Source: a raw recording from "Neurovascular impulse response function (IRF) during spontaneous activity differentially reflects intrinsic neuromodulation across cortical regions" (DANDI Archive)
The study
The authors use widefield imaging of dorsal cortex in awake, head-fixed mice to ask how spontaneous neuronal activity, neuromodulator release and haemodynamics relate. Pupil, whisking and body movement track arousal.

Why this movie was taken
It is one of many resting-state recordings, not chosen for what it shows; others include mutant-sensor controls and recordings before and after noradrenergic receptor blockade. This is a female Thy1-jRGECO1a mouse with EEG electrodes and windows over both hemispheres, without stimulus. Left: population neuronal calcium (jRGECO1a). Middle: norepinephrine (GRAB-NE). Right: total haemoglobin from reflectance (dilating vessels brighten). All show the same field, anterior up, though the picture may be rotated or mirrored. Grey is each pixel's clip median, brighter more, darker less; black is outside the exposed cortex. Ranges: calcium -6.3 to +9.8% dF/F, GRAB -3.7 to +3.5% dF/F, haemoglobin -2.0 to +2.0 uM. The 54 s excerpt (0.3 s per frame) comes from late in a 10 Hz, 6000-frame recording; in the middle and right panels every second frame is interpolated. Fluorescence was corrected for haemoglobin absorption, but vessel artefacts can remain; motion and bleaching were not corrected by the movie's makers. Single cells are not resolved. Pupil was 21-26% of eye diameter (recording median 23). No spatial scale.

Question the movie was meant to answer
How do spontaneous calcium, norepinephrine and blood volume signals vary over time and across cortex, and does their relationship depend on neuromodulation?

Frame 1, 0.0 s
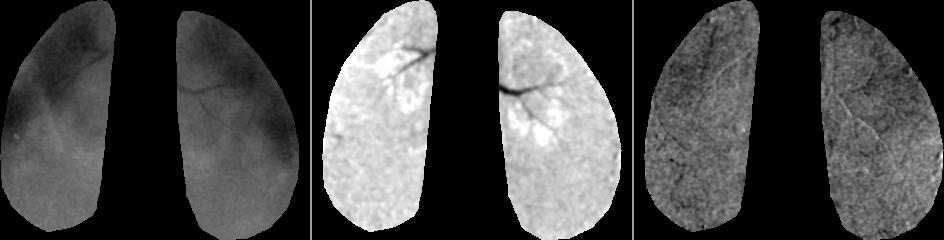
Dorsal cortex of both hemispheres is seen here through three linked systems. Thy1-expressing excitatory neurons report pooled spiking and dendritic activity through jRGECO1a. Axons from the locus coeruleus release norepinephrine, which GRAB-NE senses at the cell surface. Pial and parenchymal vessels set total haemoglobin. From other work, local neuronal activity dilates arterioles over about a second, whereas norepinephrine can constrict them through adrenergic receptors and also shifts cortical excitability. Without a stimulus, the recording asks how these opposing influences combine as arousal drifts.

At the start, norepinephrine is above its clip median across almost all of both hemispheres, as expected from a broadly projecting nucleus. Calcium is near or slightly below median posteriorly and clearly lower in anterior and lateral cortex, in a roughly bilateral pattern, so high norepinephrine is not accompanied by high neuronal activity everywhere. Blood volume is mostly below median, with a few thin vessels above it; this fits adrenergic constriction, but low preceding activity could also explain it. The strongest GRAB signal lies in patches beside branching medial vessels, which themselves read dark. Residual haemoglobin absorption or movement probably contributes there, so I would not call these patches local release sites. One frame cannot show whether norepinephrine is rising or falling.

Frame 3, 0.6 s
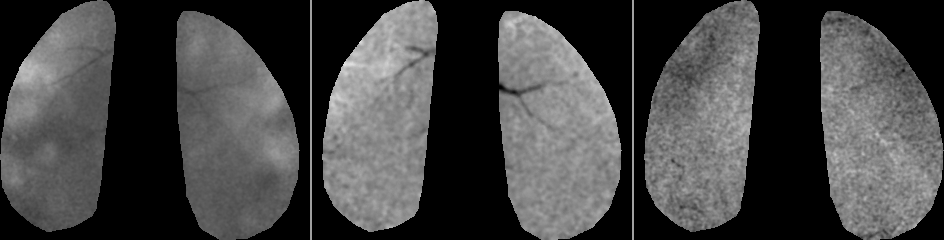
Lateral excitatory networks swing from their trough into a burst of activity within about half a second, while norepinephrine falls across both hemispheres. Calcium in the formerly quiet anterolateral cortex climbs above median on both sides, as medial and much of posterior cortex slips lower. The burst is bilateral but not synchronous: one lateral patch is already brightest at 0.3 s, whereas the opposite hemisphere is still climbing at 0.6 s. Callosal or shared thalamic drive probably links the two sides.

GRAB-NE drops almost uniformly towards median, consistent with reuptake after a release episode that began earlier. It is sampled only at the ends of this interval, and the fall is fast for this sensor, so residual haemoglobin signal may contribute. The patches beside medial vessels fade too, strengthening the case for artefact.

Blood volume rises mainly posteriorly and medially, lagging anterolaterally. It therefore does not follow the new burst; earlier activity or easing constriction could explain it.

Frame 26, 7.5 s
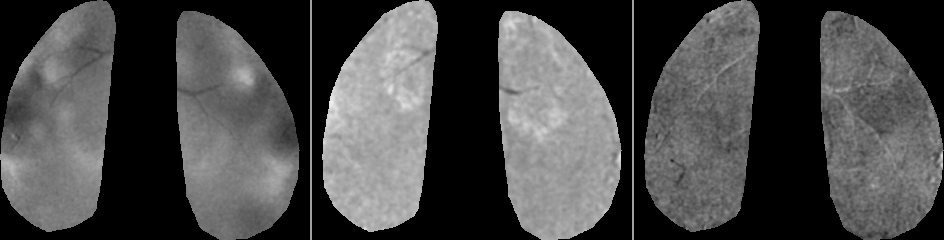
Excitatory networks keep cycling through bilateral bursts and silences, and blood volume swings behind them about every 2 s. Lateral cortex fires strongly on both sides at 1.8 s, calcium falls across cortex by 3.0 s, and a second anterolateral burst runs from 3.9 to 4.5 s. A deep anterolateral trough follows at 6.3 s, then a lateral burst at 6.9 s, and small paired foci now appear in anterior cortex. Such matched patterns suggest recurrent up-and-down states shared through callosal or thalamic connections.

Haemoglobin peaks at 3.6 s and more weakly, mostly anteriorly, at 5.4 s, each 1-2 s after a burst, with lows at 2.4, 4.8 and 7.2 s. The anterior emphasis and delay suit neurovascular coupling, but the 3.6 s rise reaches most of cortex, so a global influence adds to it. Branching medial vessels read above median from 6.0 s while surrounding tissue drains, so surface and parenchymal vessels differ.

GRAB-NE runs almost the mirror image, high at 2.4, 4.8 and 7.2 s and below median at 3.6 and 5.4 s. This weakens my earlier reading of a simple reuptake decline. Constriction is possible, but losing about 2.4% dF/F within 1.2 s is fast for norepinephrine clearance, and the returning perivascular patches suggest vessel artefact.

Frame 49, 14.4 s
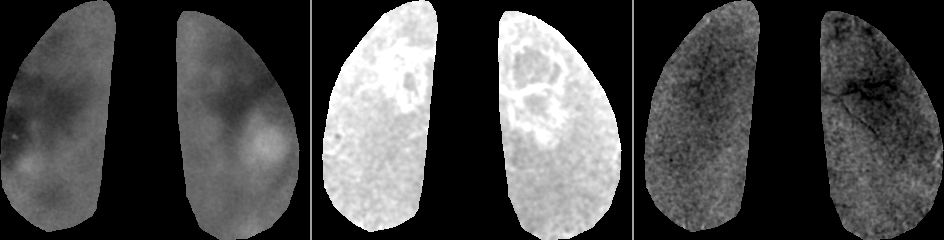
Blood volume swings through two full cycles, shaped by local neuronal activity and then probably by a cortex-wide norepinephrine surge. Haemoglobin peaks broadly at 8.4 s, falls by 10.2 s as GRAB-NE climbs, and peaks again at 13.2 s. By 12.0 s anterolateral excitatory networks fall deeply silent on both sides while some central patches stay active, and the 13.2 s rise is strongest in central and posteromedial cortex but near median anterolaterally. That regional match, about a second later, supports neurovascular coupling, although the 8.4 s rise was broader than the calcium foci before it.

Between 13.2 and 14.4 s, GRAB-NE climbs from near median to well above it across both hemispheres, and haemoglobin falls, farthest in central and medial cortex and to its lowest around anteromedial vessels. Those branches, above median at 7.5 and 8.7 s, now read dark. Body movement was higher at 12-14 s than before, which fits an arousal-linked release, and adrenergic constriction fits the vascular fall. The order within this step is unclear, and the GRAB patches around vessels still suggest artefact.

The surge accompanies strong firing: calcium bursts along both lateral margins at 13.8 s, moves into anterolateral cortex by 14.1 s, and collapses by 14.4 s, leaving one active lateral patch. Vessels constrict too soon for that burst to show its own dilation.

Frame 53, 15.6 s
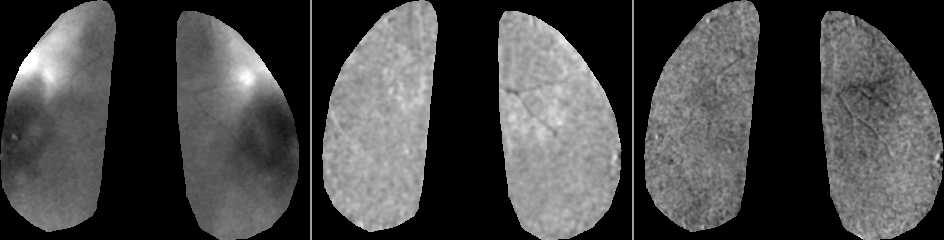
Excitatory networks fire again after a pause of about half a second, in a rapid bilateral sequence. Calcium dips anterolaterally at 14.7 s, rises in paired lateral and anteromedial patches at 15.0 s, then passes forward to the anterolateral margin and peaks there on both sides at 15.6 s, while the lateral cortex just active falls into a deep trough. This could be a travelling wave or separate sensorimotor areas recruited in turn; 0.3 s sampling cannot tell. Callosal or shared thalamic drive probably keeps the hemispheres matched.

GRAB-NE has dropped to slightly above median by 15.0 s, as haemoglobin recovers towards median. That recovery is too early to be a response to this burst, but comes about a second after the burst just before the pause, so neurovascular coupling and easing constriction both fit. A GRAB excursion lasting about a second is brief for norepinephrine release and clearance, which weakens my earlier reading of a surge. Absorption is not an easy answer either: in other mice a mutant sensor does not mirror blood volume in this way, although its vessels flicker similarly. Paired light and dark vessel edges suggest slight brain movement too. Anteromedial blood volume remains low in one hemisphere.

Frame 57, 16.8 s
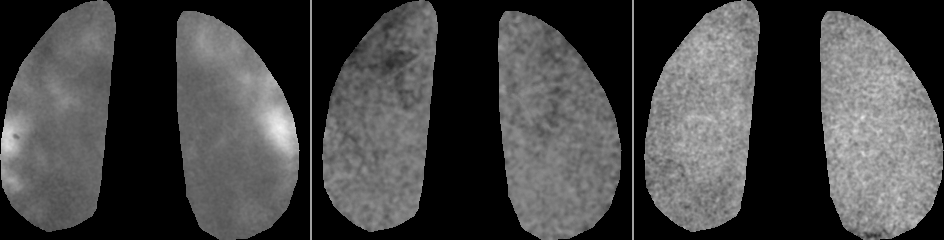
Lateral excitatory networks fire as the anterolateral burst ends, and blood volume rises across both hemispheres. By 15.9 s calcium has fallen back to near median anterolaterally, while paired foci appear where the lateral trough had been. Activity ebbs by 16.2 s, then lateral-margin foci build on both sides to 16.8 s. This quick alternation probably reflects rebound or handover between connected sensorimotor areas, with linked drive keeping the hemispheres matched.

Haemoglobin passes median by 16.2 s, first and most strongly in anterolateral cortex, and is evenly raised by 16.8 s, erasing the anteromedial deficit. The early anterolateral emphasis, within about 0.6 s of the burst there, suits neurovascular coupling, but the later breadth suggests an added global influence.

GRAB-NE stays high until 16.2 s, then falls below median by 16.8 s, most deeply in anterior cortex. Haemoglobin therefore starts rising first, so waning norepinephrine is unlikely to have triggered it, and the simple mirror image I described earlier is weakened. Vessels reversing from dark to bright in GRAB still indicate residual absorption or movement.

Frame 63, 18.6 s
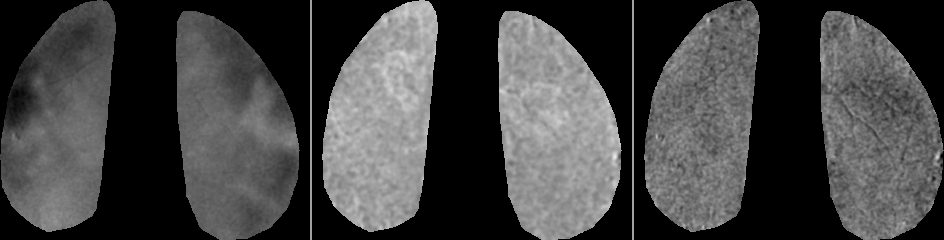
Blood volume falls across both hemispheres while GRAB-NE rises, even though lateral excitatory networks have just fired. Neurovascular coupling to the 16.8-17.1 s burst should raise lateral haemoglobin near 18 s; instead it drops below median by 17.4 s and stays there through 18.6 s, with dark branching vessels in one hemisphere. GRAB-NE climbs more gradually, from below median to clearly above it. Adrenergic constriction could contribute later, but most of the haemoglobin fall comes while GRAB-NE is only near median, so recoil from the earlier dilation or slow vasomotion fits too. One medial vessel brightens in both signals at 17.4 s, which points to movement rather than mirror-image absorption.

Excitatory activity becomes less symmetric. Calcium lingers in one hemisphere at 17.4 s, then ebbs across lateral and central cortex on both sides. A strong lateral focus at 18.3 s appears mainly in the other hemisphere and collapses within 0.3 s, so local recruitment can outrun the shared bilateral drive.

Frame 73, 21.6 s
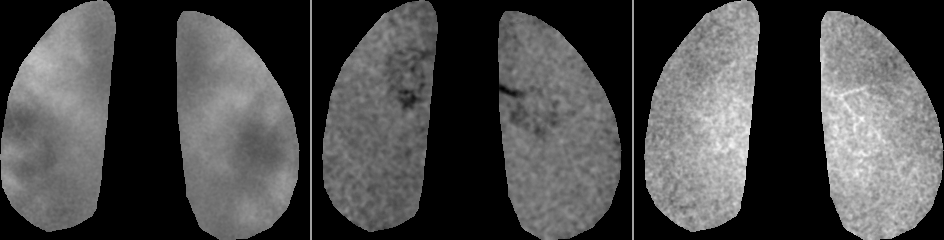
Blood volume swings from low to high across both hemispheres over about 3 s, as GRAB-NE declines from its 19.2 s high to below median. The fall in GRAB is gradual and nearly uniform through the parenchyma, whereas haemoglobin climbs most in central and posteromedial cortex and stays nearer median anterolaterally. That mismatch suggests real norepinephrine clearance, with constriction easing, rather than residual absorption alone. Absorption still probably explains much of the dark anteromedial vessels in GRAB, since branches there become haemoglobin-bright by 21.0-21.6 s.

Excitatory networks supply a competing drive. Calcium bursts along both lateral margins at 19.2 s, collapses there as a central patch fires mainly in one hemisphere at 19.5 s, and bursts again laterally on both sides at 19.8 s. Haemoglobin rises first in that one hemisphere's central cortex by 20.4 s, about a second after the central patch, consistent with local neurovascular coupling. Its later spread outruns the patch and misses the lateral emphasis of both bursts. Anterolateral and central activity at 21.6 s is too late to have started the dilation.

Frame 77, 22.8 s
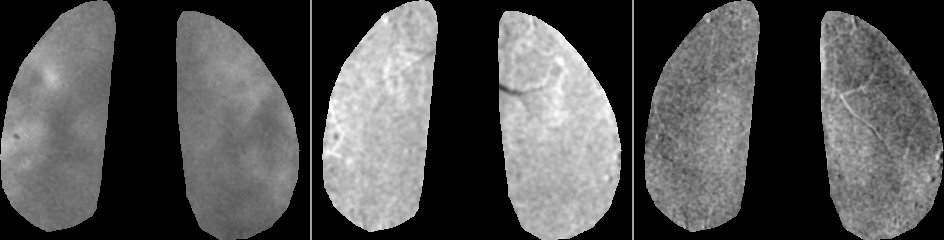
Excitatory networks across the whole dorsal cortex become active together as GRAB-NE rises and blood volume falls, probably a brief arousal event. An anterolateral focus leads in one hemisphere at 21.9 s; at 22.2 s calcium is above median in every region of both hemispheres, the highest cortex-wide mean of the clip so far, with paired posterolateral foci on top. It is still raised, most of all anterolaterally, at 22.5 s and eases by 22.8 s. Body movement has just increased and the pupil widens from 23 to 26% of the eye.

Norepinephrine release from widespread locus coeruleus axons could explain the nearly uniform parenchymal GRAB climb, from below median at 21.6 s to slightly above it at 22.2 s and well above by 22.8 s. Haemoglobin is already below median in lateral and anterolateral cortex at 22.2 s, while posteromedial cortex drains more slowly. Constriction would have to be very fast to follow this rise, so vasomotion or a shared arousal effect on vessels is also plausible. The branching anteromedial vessel stays haemoglobin-bright although surrounding tissue darkens. The anterolateral activity of 21.6-22.2 s is not followed by a local blood volume increase by 22.8 s, so something broader appears to outweigh neurovascular coupling.

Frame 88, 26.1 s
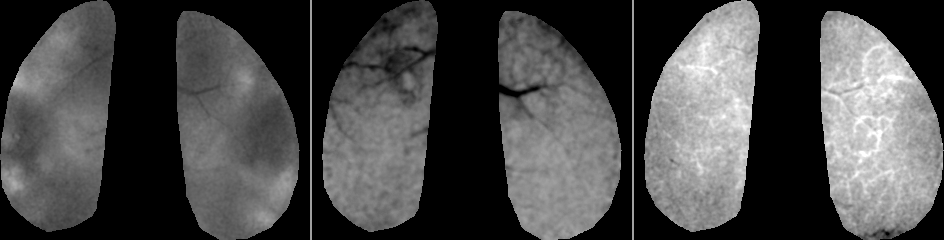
Cortical arterioles probably swing from constriction to dilation across both hemispheres, nearly reversing the blood volume low. Haemoglobin deepens to a trough at 24.0-25.2 s, darkest in central and anteromedial cortex of one hemisphere. It turns between 25.2 and 25.8 s, first in anterior cortex on both sides, and is high almost everywhere by 26.1 s. A looping network of fine vessels, dark at 24.6 s, becomes bright, as expected of interconnected pial arterioles. The larger branching medial vessel stays dark; it may be a vein, but its darkness in all three signals suggests movement or imperfect correction.

Excitatory networks first burst laterally in one hemisphere at 23.4 s and then in the other at 23.7 s, a 0.3 s handover rather than a purely one-sided event. They fall quiet, then paired anterolateral foci fire from 24.6 to 25.2 s. The dilation starts over that territory within about a second, which supports neurovascular coupling, but its later spread is much broader than the foci.

GRAB-NE dips at 23.4 s, recovers by 24.0 s, and falls from 25.2 s. By 25.8 s it has dropped anteriorly, exactly where haemoglobin rises first, while staying high elsewhere. The two turn within the same sample, so their order is unresolved, and a regional border is hard to explain by diffuse locus coeruleus axons. GRAB rings over the medial vessels later fade or darken, again favouring artefact there.

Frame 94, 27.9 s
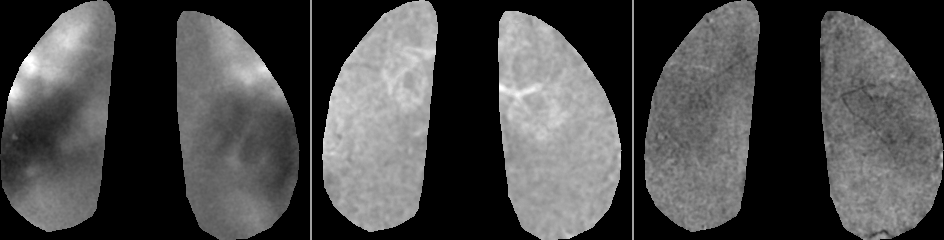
Cortical vessels complete a dilation and then drain across both hemispheres, probably as excitatory drive lapses and norepinephrine rises. Haemoglobin peaks near 26.4 s, most strongly in medial and central cortex on both sides, with looping arteriole-like vessels clearest in one hemisphere; this network fades by 27.6 s. Blood volume falls first laterally, reaching below median almost everywhere by 27.9 s. That lateral lead fits neurovascular coupling: lateral calcium was low at 25.5-26.1 s, about a second earlier, and one hemisphere's lateral cortex fell silent at 26.7-27.0 s.

GRAB-NE is lowest at 26.4 s and passes median between 27.0 and 27.6 s. It turns at the same sample as haemoglobin, so the movie cannot say whether returning norepinephrine starts the decline or only accompanies it. Anteromedial perivascular patches switch from GRAB-dark to bright, again suggesting vessel artefact.

Excitatory bursts turn one-sided at 27.0 s, then rejoin anterolaterally by 27.9 s beside deep lateral troughs, too late to have shaped this blood volume fall.

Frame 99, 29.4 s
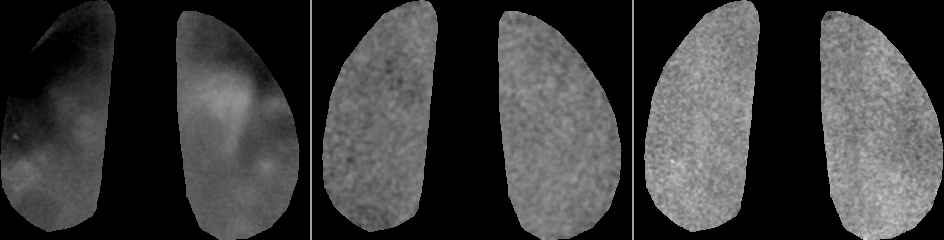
Excitatory networks pass a burst backward and inward, then fall into a widespread lull, while blood volume rebounds. Anterolateral calcium activity at 27.9 s gives way by 28.2 s to lateral and central firing where the trough had been, much more strongly in one hemisphere. Calcium drops across both hemispheres by 28.8 s and briefly recovers in central foci. By 29.4 s anterolateral cortex is silent on both sides, profoundly so in the burst-dominant hemisphere, which suggests a deep down state after strong recruitment; the opposite central cortex stays active.

Haemoglobin turns from a 28.2 s trough, with constricted-looking looping vessels, to above median by 29.4 s. It recovers earlier in the burst-dominant hemisphere, while the opposite central cortex lags, consistent with neurovascular coupling. GRAB-NE falls over the same period from its high to slightly below median, so easing constriction may broaden the dilation. Interpolation leaves their order unresolved. Dark GRAB vessels at 28.8 s fade by 29.4 s although blood volume stays high, so movement probably adds to residual absorption.

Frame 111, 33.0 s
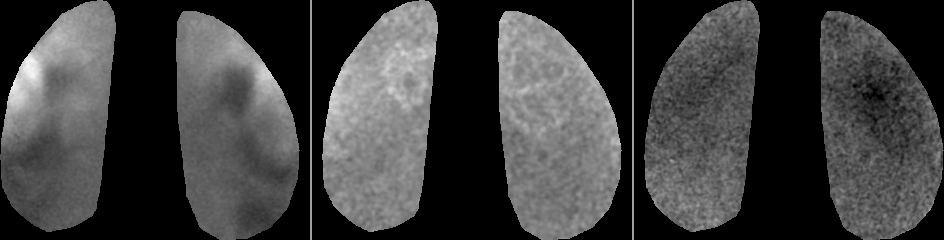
Excitatory networks alternate between hemispheres and between silence and bursts, while blood volume and GRAB-NE run through nearly two opposing swings. Calcium rebounds anterolaterally in one hemisphere at 29.7 s, bursts laterally in the other at 30.3 s, and is raised broadly, most in central and posteromedial cortex, at 30.6 s. It collapses anterolaterally on both sides by 31.8 s, over a wider area in one hemisphere, then recovers laterally, one side leading at 32.7 s and both margins active by 33.0 s.

Haemoglobin is low at 30.0-30.6 s as GRAB-NE climbs, then rebounds at 31.2 s, clearly more in the hemisphere that burst at 30.3 s, which supports neurovascular coupling at about a second's delay. It declines again to 33.0 s. GRAB-NE peaks at 32.4 s and is already falling at 33.0 s while haemoglobin sinks further, an order that suits constriction following release. The smaller first GRAB rise, however, is lost within 0.6 s, fast for norepinephrine clearance. Breathing or pulse, undersampled here, could contribute to such swings. One medial vessel is bright in both signals at 30.6 s, and paired vessel edges at 31.8 s indicate movement.

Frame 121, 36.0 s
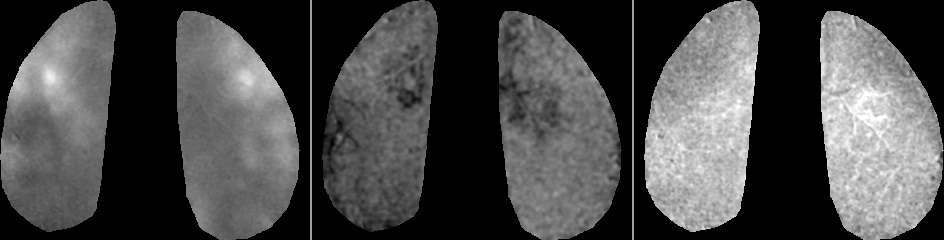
Excitatory networks carry a strong burst backward along both lateral margins, and blood volume then rises in a similar order. Calcium activity moves from anterolateral cortex at 33.0 s to lateral and posterolateral cortex by 33.9 s, leaving a deep anterolateral trough that lasts through 34.5 s. These intermediate positions favour a travelling wave more than the earlier sequences did, though serial recruitment of linked areas remains possible. A second lateral burst, much stronger in one hemisphere, fires at 34.8 s and becomes paired posterolateral foci at 35.1 s, before paired anterior foci at 36.0 s.

Haemoglobin recovers from its 33.0 s low almost uniformly at first, then climbs fastest laterally at 34.8 s, about a second after the first burst, and centrally and medially by 35.4-36.0 s, while anterolateral cortex lags after its trough. That regional order supports neurovascular coupling, although the medial spread outruns the bursts. One hemisphere's looping vessels fill, consistent with arteriolar dilation.

GRAB-NE slips below median by 33.6 s and is lowest at 36.0 s, interrupted by a partial rebound at 35.4 s that spares the lateral cortex of the strongly bursting hemisphere. Easing constriction could broaden the dilation, but the interruption and the GRAB-dark perivascular patches over haemoglobin-rich vessels mean artefact cannot be excluded, and paired vessel edges at 35.4 s indicate movement.

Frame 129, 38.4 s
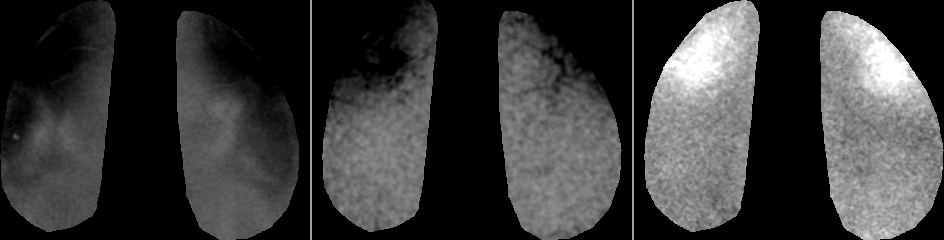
Excitatory networks fire a strong paired anterolateral burst, and vessels in the same territory dilate within about a second, the clearest neurovascular coupling so far. Calcium rises there at 36.9 s beside lateral troughs and stays high until 37.8 s, reaching briefly back along both lateral margins at 37.5 s before drawing forward again. Weaker central and posterolateral patches remain at 38.1 s, and by 38.4 s anterior cortex is profoundly silent, probably a synchronised down state after strong recruitment.

Haemoglobin first falls across both hemispheres, to a trough near 37.2 s, while GRAB-NE recovers towards median. It then climbs selectively over the burst zone from 37.8 s, by about 1.7 uM to 38.4 s, while posterior cortex stays nearer median.

GRAB-NE drops steeply over that same zone from 37.8 s but stays only slightly below median elsewhere. Diffuse locus coeruleus axons are unlikely to produce so sharp a border, so an optical effect tied to the dilation is more likely than local clearance. Residual haemoglobin absorption is the obvious candidate, although a mutant sensor in other mice shows no such inverse relation under larger blood volume swings. Anterior calcium collapses mainly after haemoglobin is already high, so the same effect could deepen that trough but hardly started it.

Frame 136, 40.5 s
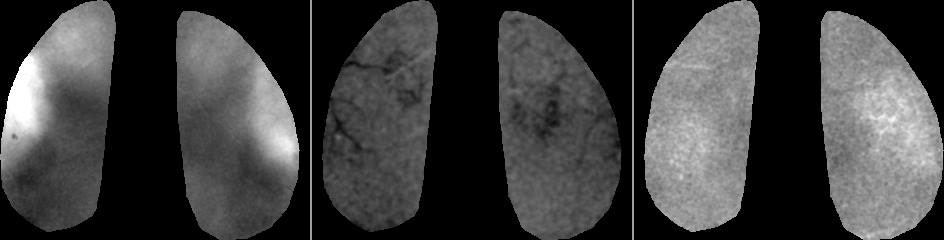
Excitatory networks leave the anterior down state and resume bursting along the lateral margins, while the anterior dilation drains. By 38.7 s anterior calcium is back near median in one hemisphere and partly recovered in the other although haemoglobin there is still high, so residual absorption was not the main cause of that trough. The recovery is not held: anterolateral cortex sinks again at 39.3 and 40.2 s, deepest in one hemisphere. Lateral bursts shift posterolaterally by 39.0 s, give way to lateral troughs beside active central cortex by 39.9 s, and return strongly on both sides at 40.5 s.

Anterior haemoglobin nears median by 39.6 s; lateral and central cortex, including looping arteriole-like vessels, then fills modestly. That relocation, about a second after the bursts, supports neurovascular coupling.

GRAB-NE loses its anterior border and falls below median across cortex, mostly between 39.0 and 39.6 s. Posterior haemoglobin barely changes, so norepinephrine clearance is plausible. The animal is still and its pupil is among its smallest of the clip, which fits low locus coeruleus output, though vessel edges betray some movement at 39.6 s. A small lateral calcium spot reverses contrast with its surroundings, so it is probably an unresponsive blemish.

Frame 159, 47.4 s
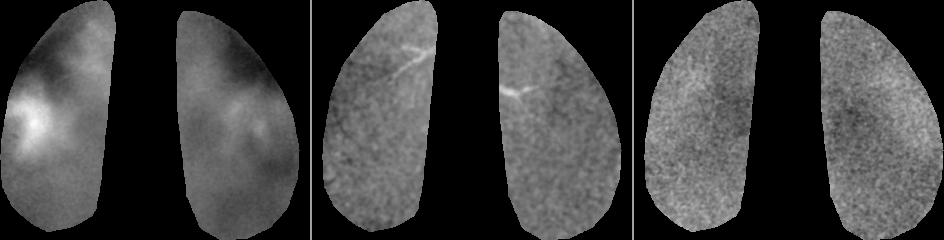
Norepinephrine signalling stays low for several seconds in a still, small-pupilled animal, and blood volume stays high; GRAB-NE then climbs back and blood volume drains. GRAB-NE holds well below median from 40.8 to 45.0 s while movement sits at its floor and the pupil is 21-22% of the eye, and it recovers as movement returns at 46-48 s. Haemoglobin is above median over much of both hemispheres through 45.0 s and falls by 47.4 s, lowest in medial and central cortex. This slower plateau, matched by independent arousal measures, fits weak adrenergic tone permitting sustained dilation better than undersampled pulsation or absorption alone. Vessel edges at 45.0 s indicate movement, and GRAB-bright medial branches lacking clear haemoglobin counterparts at 47.4 s are probably artefact, not release.

Excitatory networks keep cycling, but around a lower mean from 43 s. A bilateral anterolateral burst at 40.8 s gives way to lateral bursts at 42.0-42.6 and 43.8 s, then calcium falls widely at 44.4 and 46.2 s. Lateral cortex recovers first in one hemisphere at 47.1 s and in the other at 47.4 s, a staggered handover. Haemoglobin lingers at 46.2 s over paired anterolateral foci active repeatedly from 43.5 to 45.9 s, suggesting local neurovascular coupling, but the lateral bursts leave no comparably strong imprint.

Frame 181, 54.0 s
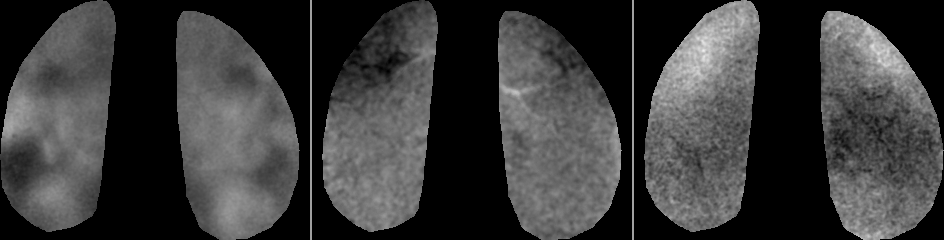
Excitatory drive collapses across cortex after a norepinephrine rise, blood volume sinks centrally and posteriorly, and renewed anterior firing then brings an anterior dilation. Anterolateral calcium bursts on both sides at 49.5 s, centromedial cortex at 50.1 s, and lateral and anterolateral cortex together at 51.3 s. Lateral and central networks then fall deeply silent, and at 52.2 s anterolateral cortex follows. Lateral foci rebound at 52.8 s and anterolateral cortex fires again from 53.1 to 53.7 s.

Haemoglobin is broadly high at 48.0-48.6 and 50.4-51.0 s, then sinks to a trough near 52.8 s. Anterior cortex recovers from 53.4 s and is high by 54.0 s, within about a second of the 53.1 s burst, while central and posterior cortex, still quiet until 53.4 s, stays low. This match supports neurovascular coupling.

GRAB-NE is lowest at 48.0 s, peaks across cortex at 51.6 s after a spell of body movement, and is back below median by 52.2 s. The haemoglobin trough comes about a second after that peak, the order expected of adrenergic constriction, and pure mirror-image absorption fits poorly there. By 54.0 s, however, GRAB darkens over the anterior dilation, as at 38.1 s, so an optical effect of the dilation probably dominates that border. Paired vessel edges at 48.6 s indicate movement.

